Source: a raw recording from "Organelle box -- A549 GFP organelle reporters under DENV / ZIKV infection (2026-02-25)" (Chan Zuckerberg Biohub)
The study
Live human lung adenocarcinoma A549 cells, each well carrying one GFP-tagged organelle marker, were imaged in 3D on a spinning-disk confocal under four conditions: two uninfected replicate wells, Dengue virus and Zika virus. The collection allows organelle markers to be compared over time with and without infection.

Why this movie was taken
It is one of 17 uninfected control fields for this marker (wells A4 and B4), to set beside Dengue (well C4) and Zika (well D4) fields with the same layout and contrast. It was not chosen for any event. Left: GFP-tagged ATP1B3, a plasma membrane marker, as a maximum projection that may not span the whole cell depth; gamma 0.7, and the brightest parts can saturate. Right: label-free phase reconstructed from brightfield, one plane. Scale 0.352 µm per pixel. There are only 4 frames, at 0, 6, 12 and 18 h after the first, so cells can move, divide or detach unseen between them. No virus was added to this well. There is no correction for bleaching, drift or focus. Fields of one well may overlap and are not independent replicates.

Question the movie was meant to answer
Without virus, do the ATP1B3 signal, cell shape and cell coverage change over 18 h, and if so how?

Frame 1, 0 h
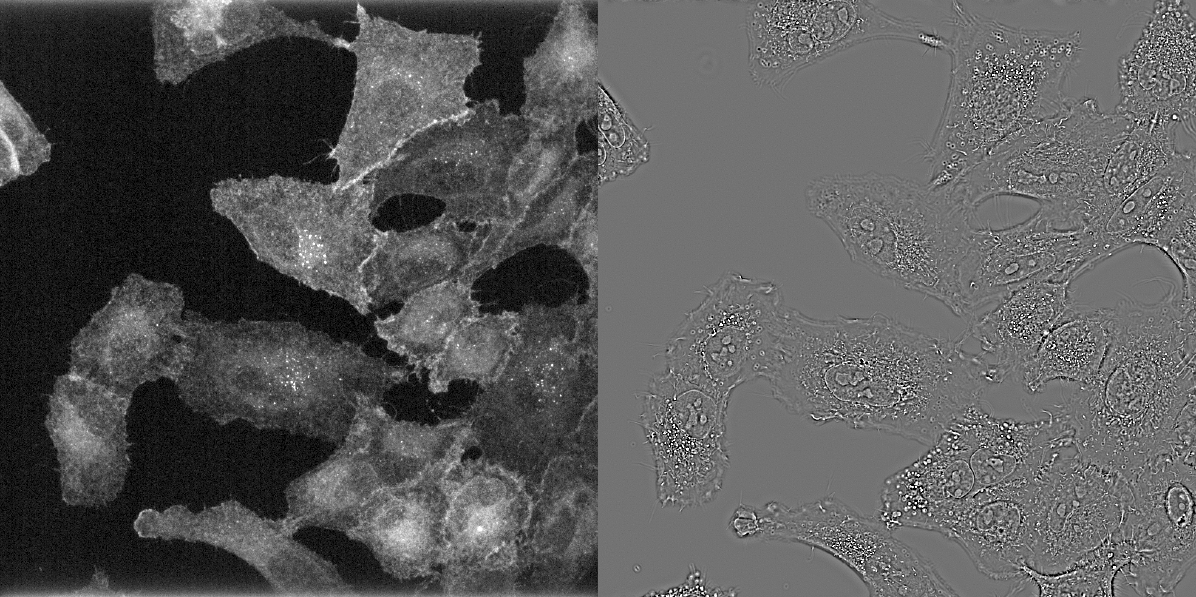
These are A549 cells, a lung adenocarcinoma line with epithelial character, spreading on a surface they only partly cover. Their GFP tag is on ATP1B3, a β subunit of the Na⁺/K⁺-ATPase. In other work, β subunits help the catalytic α subunit fold, leave the ER and reach the plasma membrane, where the pump exports three Na⁺ for every two K⁺ imported, sustaining ion gradients and cell volume. The tag reports where the β subunit is, not pump activity. With no virus added, this well shows how much membrane, shape and coverage change through growth and migration alone.

At the start, cells form a loosely joined sheet with gaps, bordered by open substrate and a few outlying cells. ATP1B3 covers whole cell surfaces and is stronger along some contacts, where two membranes meet and probably stand upright or overlap, adding signal in projection. Several cells also hold clustered puncta near the nucleus, probably endosomes, lysosomes or Golgi-derived carriers handling the protein; one marker cannot separate these. Fine membrane fibres at a free corner could be filopodia or retraction fibres. The cells are flat and well attached, with intact nuclei and prominent nucleoli in phase, so most look healthy and in interphase. Brightness differs between neighbours, probably through expression and cell thickness.

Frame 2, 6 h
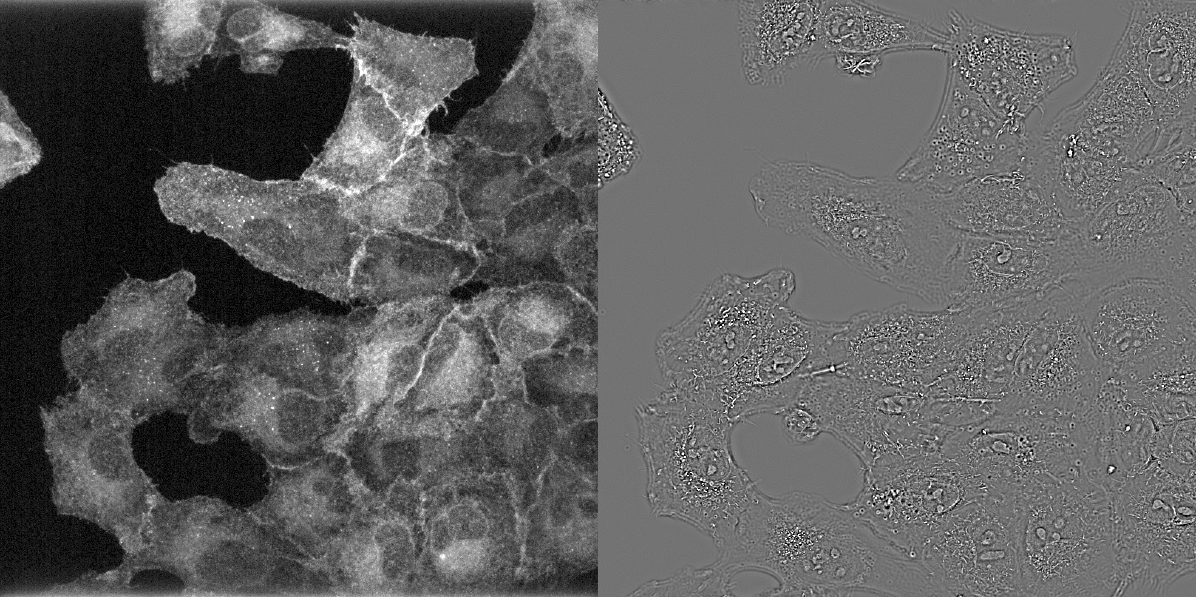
The cells are closing up into a more continuous sheet by spreading and migrating, and ATP1B3-bearing membrane now covers about 70% of the field, up from just under 60%. The three main interior gaps, roughly 200 to 650 µm² each, have shrunk to one hole of about 45 µm², and cells at the lower left now ring an open patch of substrate. The cell facing open space keeps its contacts behind while its free end advances about 20 µm. Its nucleus barely moves, yet its ATP1B3 puncta, with the granular cytoplasm around them, now lie mostly ahead of the nucleus rather than behind it, possibly because its endosomal or Golgi region has reoriented toward the free edge.

More cell borders carry strong ATP1B3 as new contacts form, probably from apposed or overlapping membranes; in other epithelia β1 subunits also adhere between cells [PMC12040271], but nothing here shows that β3 does. The brightest puncta have meanwhile roughly halved in number, so the perinuclear pool may be dispersing, though focus could contribute. Where one broad cell stood at the upper edge, two now share a bright contact; they fill much of its former outline and both carry its round vesicles, so an unseen division is likelier than an arriving neighbour. In several cells, diffuse perinuclear ATP1B3 outlines dark nuclei, perhaps an ER–Golgi pool or thicker cytoplasm. Flat cells with clear nucleoli suggest crowding without widespread damage.

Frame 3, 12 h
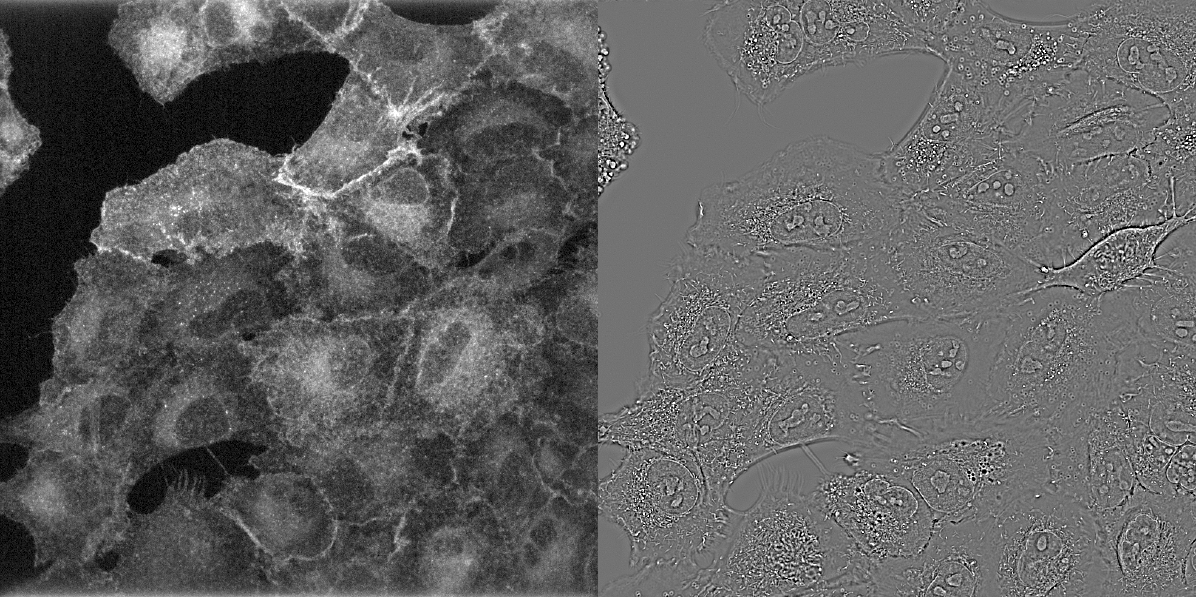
The cells have closed most of the open wedge between the leading cell and the group below it, by continued spreading and migration, and now cover about 83% of the field. The leading cell's front has moved about 23 µm outward and its nucleus, nearly still before, has followed by about 20 µm; its flank now meets its neighbours, leaving one small hole. Its ATP1B3 puncta still lie mostly ahead of the nucleus, consistent with a reoriented endosomal or Golgi region. Its rear has replaced a straight, bright contact with a ragged fringe, probably protrusions overlapping neighbours or a junction being remodelled.

Strong contact signal is therefore not simply accumulating: it persists beside the cell above, but the length of strongly marked border in the centre has more than halved. Flattening or less overlap could explain that; bleaching alone fits poorly, because mean ATP1B3 over the cells falls only about a tenth, back to its starting level. The lower patch has halved to about 550 µm², and is spanned by a thin fibre and edged by comb-like fibres, either retraction fibres or filopodia.

A thick, spindle-shaped cell stands out in phase among the flat cells at the right, beside a narrow gap, perhaps retracting, migrating, or thickened around a division. Two lower cells show dark droplets, possibly lipid; droplet-laden cells already stood in this group at 0 and 6 h, so this is not a new state. Most nuclei look intact.

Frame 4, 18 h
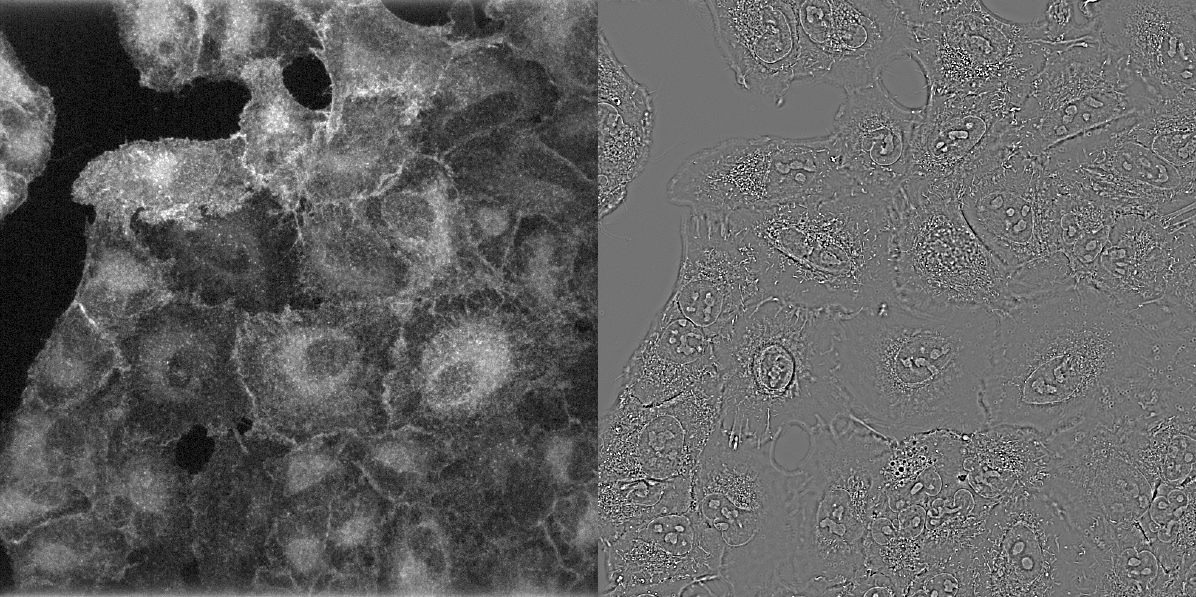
The cells keep filling open substrate and packing more closely, now over about 90% of the field. The lower patch has shrunk to a hole of about 165 µm², and a small cell with its own nucleus now bridges the leading cell and the upper group, enclosing another gap. At the left margin, two close nuclei, each about a third smaller than the single nucleus there before, flank a new bright ATP1B3 contact, so division probably adds to migration, though none was caught.

The leading cell's outward advance has slowed to about 6 µm, but the cell has not stopped: its nucleus shifted about 20 µm sideways, toward the upper gap, as its lower flank drew in and its dim neighbour moved up into the space. Its footprint roughly halved, to near 1,000 µm², while its ATP1B3 brightened by about a quarter. It could have contracted and thickened, or it could have divided: the bridging cell behind it is equally bright, and together the two cover nearly the earlier footprint. Its bright lower margin probably overlaps the dim neighbour, while the membrane behind it is ragged and interlaced. Its discrete puncta have given way to a bright haze ahead of the nucleus, and bright puncta are now scarce in all the cells.

The spindle cell is gone; closely packed nuclei lie near its position, so it may have flattened, moved or divided. Most nuclei look intact. Without virus, coverage rises over 18 h, while ATP1B3 shifts with contacts and cell shape and its mean level over the cells stays nearly flat.

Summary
These A549 cells spread, migrate, multiply and make contacts until they cover most of the available substrate. Their tagged Na⁺/K⁺-ATPase β subunit, ATP1B3, follows the membrane as this happens. At 0 h the cells form a loose, gapped sheet, with ATP1B3 across cell surfaces, along some contacts and in perinuclear puncta. By 6 h they have nearly closed the three main interior gaps, and ATP1B3 marks more borders strongly. By 12 h a leading cell has pushed outward and the cells behind it have filled most of the neighbouring wedge; several central borders are now less distinct, while a bright contact persists beside the leading cell. By 18 h the lower gap is a small hole, and the leading cell, after shifting sideways, covers about half its earlier area and is brighter, with an equally bright small cell bridging it to the upper group. Nuclei rise from about 25 to about 40 by eye, roughly in step with coverage, so spreading alone does not explain the filling. Division probably contributes, since A549 cells divide about every 21 h in other work [PMC4964947], but none was caught, and cells may also have entered the field.

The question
Partly answered. Coverage clearly rises, from just under 60% at 0 h to about 90% at 18 h, with gains in every interval; three other uninfected fields also gain in every interval, ending at about 70 to 93%. Cell shape changes mainly by position: edge cells elongate and then shorten or narrow, while some central cells become broad and flat. Area per nucleus stays near 1,000 µm², and no widespread rounding or loss appears. ATP1B3 redistributes, with strong contacts at 6 h and weaker central borders from 12 h. That rise and fall is not shared by all the other uninfected fields. The brightest puncta thin out, from 38 to 8 detected, and fall in all four uninfected fields; clearance, dispersal or focus could explain it. Mean displayed signal over the cells rises about a tenth at 6 h and then returns to its starting level. Per-cell abundance cannot be judged, because thickness, focus, saturation and bleaching remain uncontrolled. Four uninfected fields from two wells give only a rough idea of variation and say nothing of a viral effect.

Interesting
First, the leading cell's ATP1B3 puncta lie mostly behind its nucleus at 0 h but ahead at 6 and 12 h, and a bright haze lies ahead at 18 h. The puncta switch sides before the nucleus moves. Its endosomal or Golgi region may reorient toward free space. I am moderately sure of the position and unsure of the compartment; Golgi, Rab11 and LAMP1 markers at 5–10 min intervals would test this.

Second, its straight, bright rear contact at 6 h becomes a ragged fringe by 12 h, and interlaced membrane lies behind it at 18 h. Overlapping protrusions, junction remodelling or, at 18 h, a division could explain this. The change is clear, its cause uncertain; z-stacks with E-cadherin and actin markers, plus mosaic tagging and shorter intervals, could separate them.

Third, droplet-bearing cells are visible in the lower group from 0 h onward, and a similar patch at 18 h lies above several closely packed nuclear profiles. Lipid storage, stress, or crowded or multinucleate cells are possible; since droplets are present from the start, they are not a late response to crowding. My confidence is low, including whether these are the same cells; BODIPY, DNA and membrane stains with lineage tracking would help.

